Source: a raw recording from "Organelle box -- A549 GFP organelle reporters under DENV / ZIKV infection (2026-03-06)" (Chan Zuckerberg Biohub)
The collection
Live A549 human lung adenocarcinoma cells, each well carrying one GFP-tagged organelle marker, were imaged in 3D every 6 h on a spinning-disk confocal in two uninfected wells, a dengue-virus well and a Zika-virus well. For this marker there are 9 dengue, 8 Zika and 18 uninfected fields. Fields of one well may overlap and are not independent replicates.
This movie: one field of dengue well C1, not chosen for what it shows. Left: GFP-tagged MAP4, a microtubule marker, as the archive's maximum projection, which may not span the cells' whole depth. Right: label-free phase of the same field, one plane, reconstructed from brightfield. Four frames, 0, 6, 12 and 18 h after the first; filming began a few hours after virus was added, exact delay and dose not given. Scale 0.353 µm per pixel. Fluorescence is reduced in size and shown with gamma 0.7 and fixed contrast; the brightest parts can saturate. Bleaching, drift and focus are uncorrected. No channel reports which cells are infected, and cells can move, divide or detach unseen between frames.

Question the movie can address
In a well given dengue virus, what happens over 18 h to the MAP4 pattern and to the shape, number and arrangement of the cells, and does it differ from uninfected fields?

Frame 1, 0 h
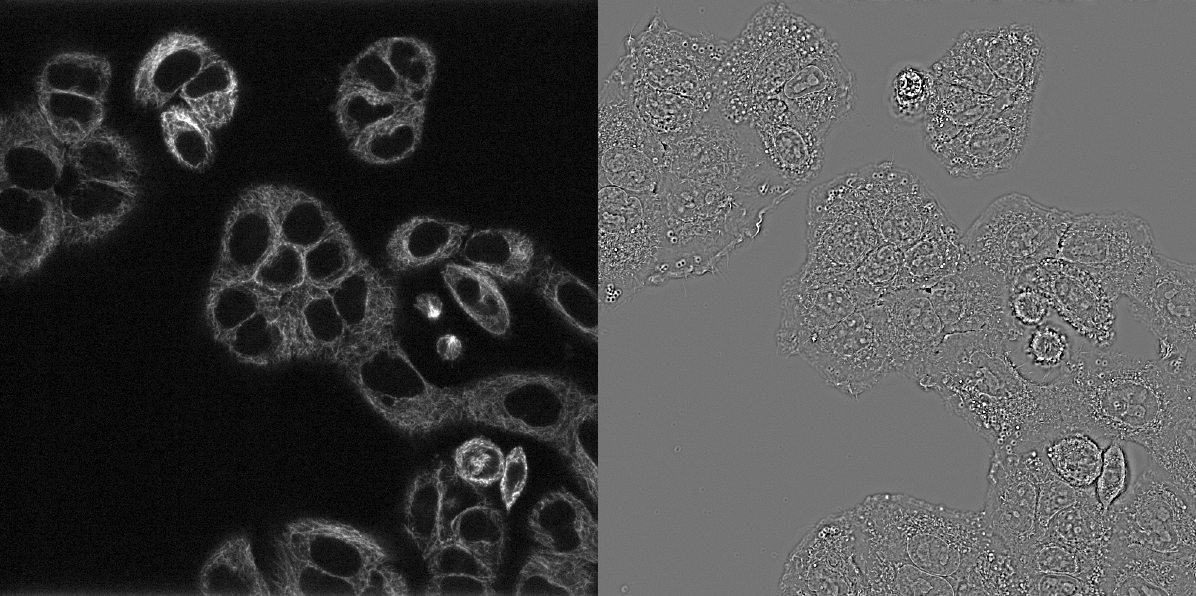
These A549 cells are lung epithelial cells that grow as adherent islands, and their microtubules give them shape, position the nucleus and carry organelles and cargo. MAP4 binds along microtubules and stabilises them, so MAP4-GFP reports the polymer network but also depends on how much MAP4 each cell expresses and how much is bound. Dengue virus copies its RNA on remodelled ER membranes, and other work links flavivirus infection to cytoskeletal rearrangement and later cell death. The experiment asks whether such changes appear over 18 h, and only the uninfected fields can show whether they are specific to virus.

A few hours after virus addition, most cells look healthy: they lie flat in cohesive islands beside open substrate, with fine filament meshworks wrapping nuclei that exclude MAP4. Signal varies between neighbours, probably through expression or cell height. Phase shows cell margins extending beyond the MAP4 signal, so the projection probably misses some thin, low regions.

A few cells are rounded. Two small neighbours have filaments converging on one bright focus each, possibly daughters of a recent division, though shrinking cells are an alternative. A larger round cell has a cortical ring around a central tangle and may be entering mitosis. A granular, rounded body beside the upper island lacks MAP4 signal and may be dead. None of this identifies infection.

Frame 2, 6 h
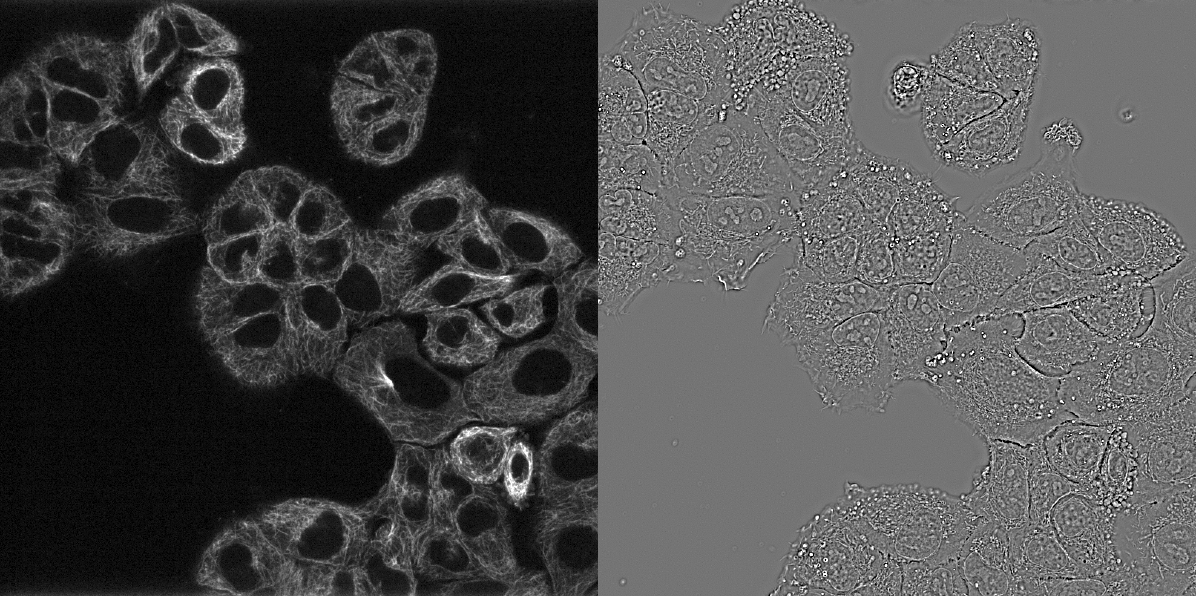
The cells are knitting their islands together, and their microtubule networks remain extended, with no widespread collapse. Cell-covered area in phase rises only from about 61 to 69%, whereas the MAP4-visible area rises by half. Uninfected fields make a similar jump, so much of it is probably thin regions becoming detectable as cells settle or focus changes, rather than new ground or a virus effect. The gap that held the two small rounded cells is now filled by flat cells with filament meshworks around their nuclei. Two of these are probably that pair re-spread, which favours recent daughters over shrinking cells. The gap also holds one more cell than before, so an unseen division or a cell moving in is likely. The central island, already joined to the right-hand cells, now also meets the left-hand island.

The round cell with the central tangle still sits beside its narrow neighbour, now with a meshwork around one nucleus, so my suggestion that it was entering mitosis looks unlikely. A large flat cell has gained a bright focus beside its nucleus with filaments fanning out, probably microtubules gathered at a centrosome. Its nucleus is about 250 µm², over twice the typical size here, so preparation for division is one explanation. In other work Zika virus draws microtubules toward the nucleus in some cell types (PMC10766649), but one cell cannot show that here.

Loss is slight: the granular body persists and another, without evident MAP4 signal, now protrudes from an island edge.

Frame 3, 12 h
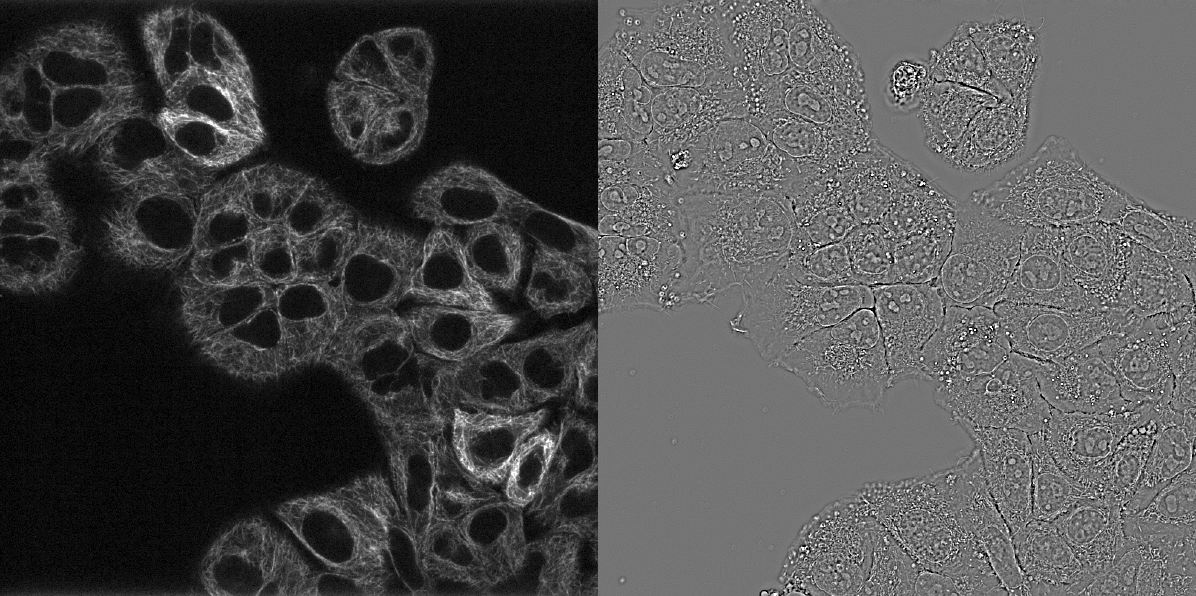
The cells now mainly pack together, and their microtubules stay long and filamentous 12 h into filming, so there is still no general cytoskeletal collapse. Covered area grows only slightly, from about 69 to 71%. The strongly labelled round cell and its narrow neighbour have flattened into broader, angular cells with filaments running to their corners, so they were not dying. The large cell next to the former bright focus appears to be replaced by two cells. Its nucleus measured roughly 230 µm² and theirs about half that each, which favours daughters of an unseen division, though rearrangement remains possible.

The bright focus has gone, so it was not a lasting perinuclear rearrangement. In about its place, filaments cross a lobed, MAP4-free area, where phase shows one outlined nucleus beside smaller rimmed bodies. Several nuclei are therefore more likely than one indented nucleus. They could be a multinucleate cell, perhaps after an abnormal division of the large-nucleus cell, or overlapping neighbours; neither indicates infection.

The body protruding from the island edge is no longer visible, and the cell there has extended to a point; the body may have detached or been drawn back in. The granular body beside the isolated island persists, and a smaller dark one now lies on the left-hand island, so some death or shedding is possible. Continued packing suggests most cells remain viable, without showing whether they are infected.

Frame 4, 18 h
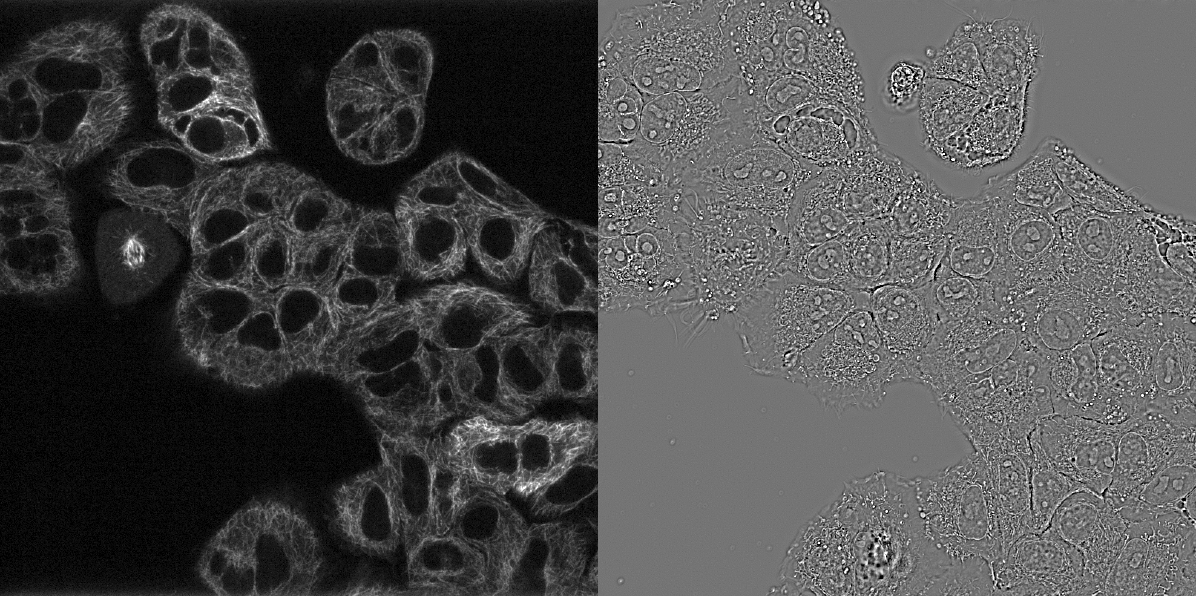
The microtubules remain long and filamentous at 18 h, and at least one cell is now dividing, the clearest evidence so far that growth continues. Between the left-hand and central islands, a cell has lost its interphase meshwork and concentrates MAP4 in a compact central spindle within a diffuse cytoplasm. Mitotic cells dismantle their interphase array to build a spindle, and mitotic phosphorylation lowers MAP4's affinity for microtubules in other work (PMC7479186), which could add to the haze. Similar spindles appear in uninfected fields, so this is ordinary division. At the tip of the right-hand island, two nuclei, each roughly half the size or less, replace one large one, probably after an unseen division.

The strongly labelled pair has spread further. In the formerly lobed area, filaments separate two elongated MAP4-free spaces, with smaller ones beside them that match small outlined bodies in phase. Several nuclei, possibly including micronuclei, now fit better than one indented nucleus. A cell of the left-hand island likewise holds several small outlined nuclei in one MAP4-free area.

In the strongly labelled upper island, MAP4-free crescents have opened around a rounded body that contains a nucleus and hazy cytoplasm, suggesting one cell inside another or vacuoles around the nucleus. Smaller clear spaces edge a cell of the isolated island. A dark granular cluster, possibly dying or engulfed material, lies over a lower-island cell. None of these identifies infection.

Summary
A549 cells use microtubules to hold their shape, position the nucleus and build spindles. MAP4-GFP follows this network, though its brightness also depends on expression and binding. At 0 h, most cells formed flat islands with filament meshworks around nuclei, and a few were rounded. By 6 h, cells had filled the gap holding two rounded cells and the central island had met the left-hand one. Covered area rose from about 61% at 0 h to 69, 71 and 73%; the larger jump in MAP4-visible area by 6 h also occurred in uninfected fields. A focus of filaments beside one large nucleus, probably a centrosomal array, appeared at 6 h and was gone by 12 h, when several nuclei lay in about its place. By 12 h, the strongly labelled round cell and its narrow neighbour had flattened. Elsewhere, one large nucleus was twice replaced by two smaller ones, probably through unseen divisions. At 18 h, one cell had replaced its interphase network with a spindle, direct evidence of mitosis. Most others kept long filaments. Local signs of possible stress were a persistent granular body and, at 18 h, crescents around one nucleus-containing body and a dark cluster in the lower island.

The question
The movie answers partly. In this dengue-exposed field, cells packed together and probably increased in number, while MAP4 stayed filamentous throughout, with no general collapse or widespread rounding. Four uninfected fields from two wells, and a second dengue field, look broadly the same: long filaments at every time, closing gaps, and a similar fine texture of the MAP4 network. Spindles appear in three of those four uninfected fields, and bright filament foci occur in uninfected cells too. Covered area grew by 12 and 14 percentage points in the two dengue fields and by 14 to 33 in the uninfected ones. Starting densities differed, cells entered and left, and all dengue fields come from one well, so this is not evidence of slower growth. No gross dengue effect is therefore evident, but it is not known which cells, if any, are infected. Low infection, a late effect, or infection without gross microtubule change would all fit. In other work Zika virus gathers microtubules around the nucleus in Huh7 cells but reportedly not in U2OS cells (PMC10766649), so cell type may matter. Six-hour gaps hide divisions and deaths, and the projection may miss thin regions.

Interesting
1. The mitotic cell at 18 h has a clear spindle but lacks the sharp, bright phase margin seen around most other mitotic cells examined in uninfected and dengue fields. An angular outline alone is not unusual, since some uninfected mitotic cells are angular too. It may be less rounded, held by its neighbours, or caught early or late. The spindle is clear; incomplete rounding is moderately certain. Imaging every few minutes with DNA and cortical actin labels would test it.

2. The crescents at 18 h enclose a body with its own nucleus and cytoplasm, which resembles a cell inside another's vacuole. Such entosis occurs in epithelial cancer lines and can be driven by mitosis (PMC5505699). A second dengue field has a similar structure at 18 h; none with such clear crescents was evident in the four uninfected fields, too few to claim a link. Vacuoles or retraction between cells remain possible. Confidence is low. Membrane and lysosome labels in 3D, with viral antigen staining and all uninfected fields counted, would test this.

3. The dark cluster at 18 h overlies a MAP4-free space, and a large, filament-rich cell next to it at 12 h is no longer recognisable there. That cell may have died and been engulfed, or simply moved while the cluster formed independently. Confidence is low. Faster imaging with a nuclear label and a death dye, compared across uninfected fields, would test this.

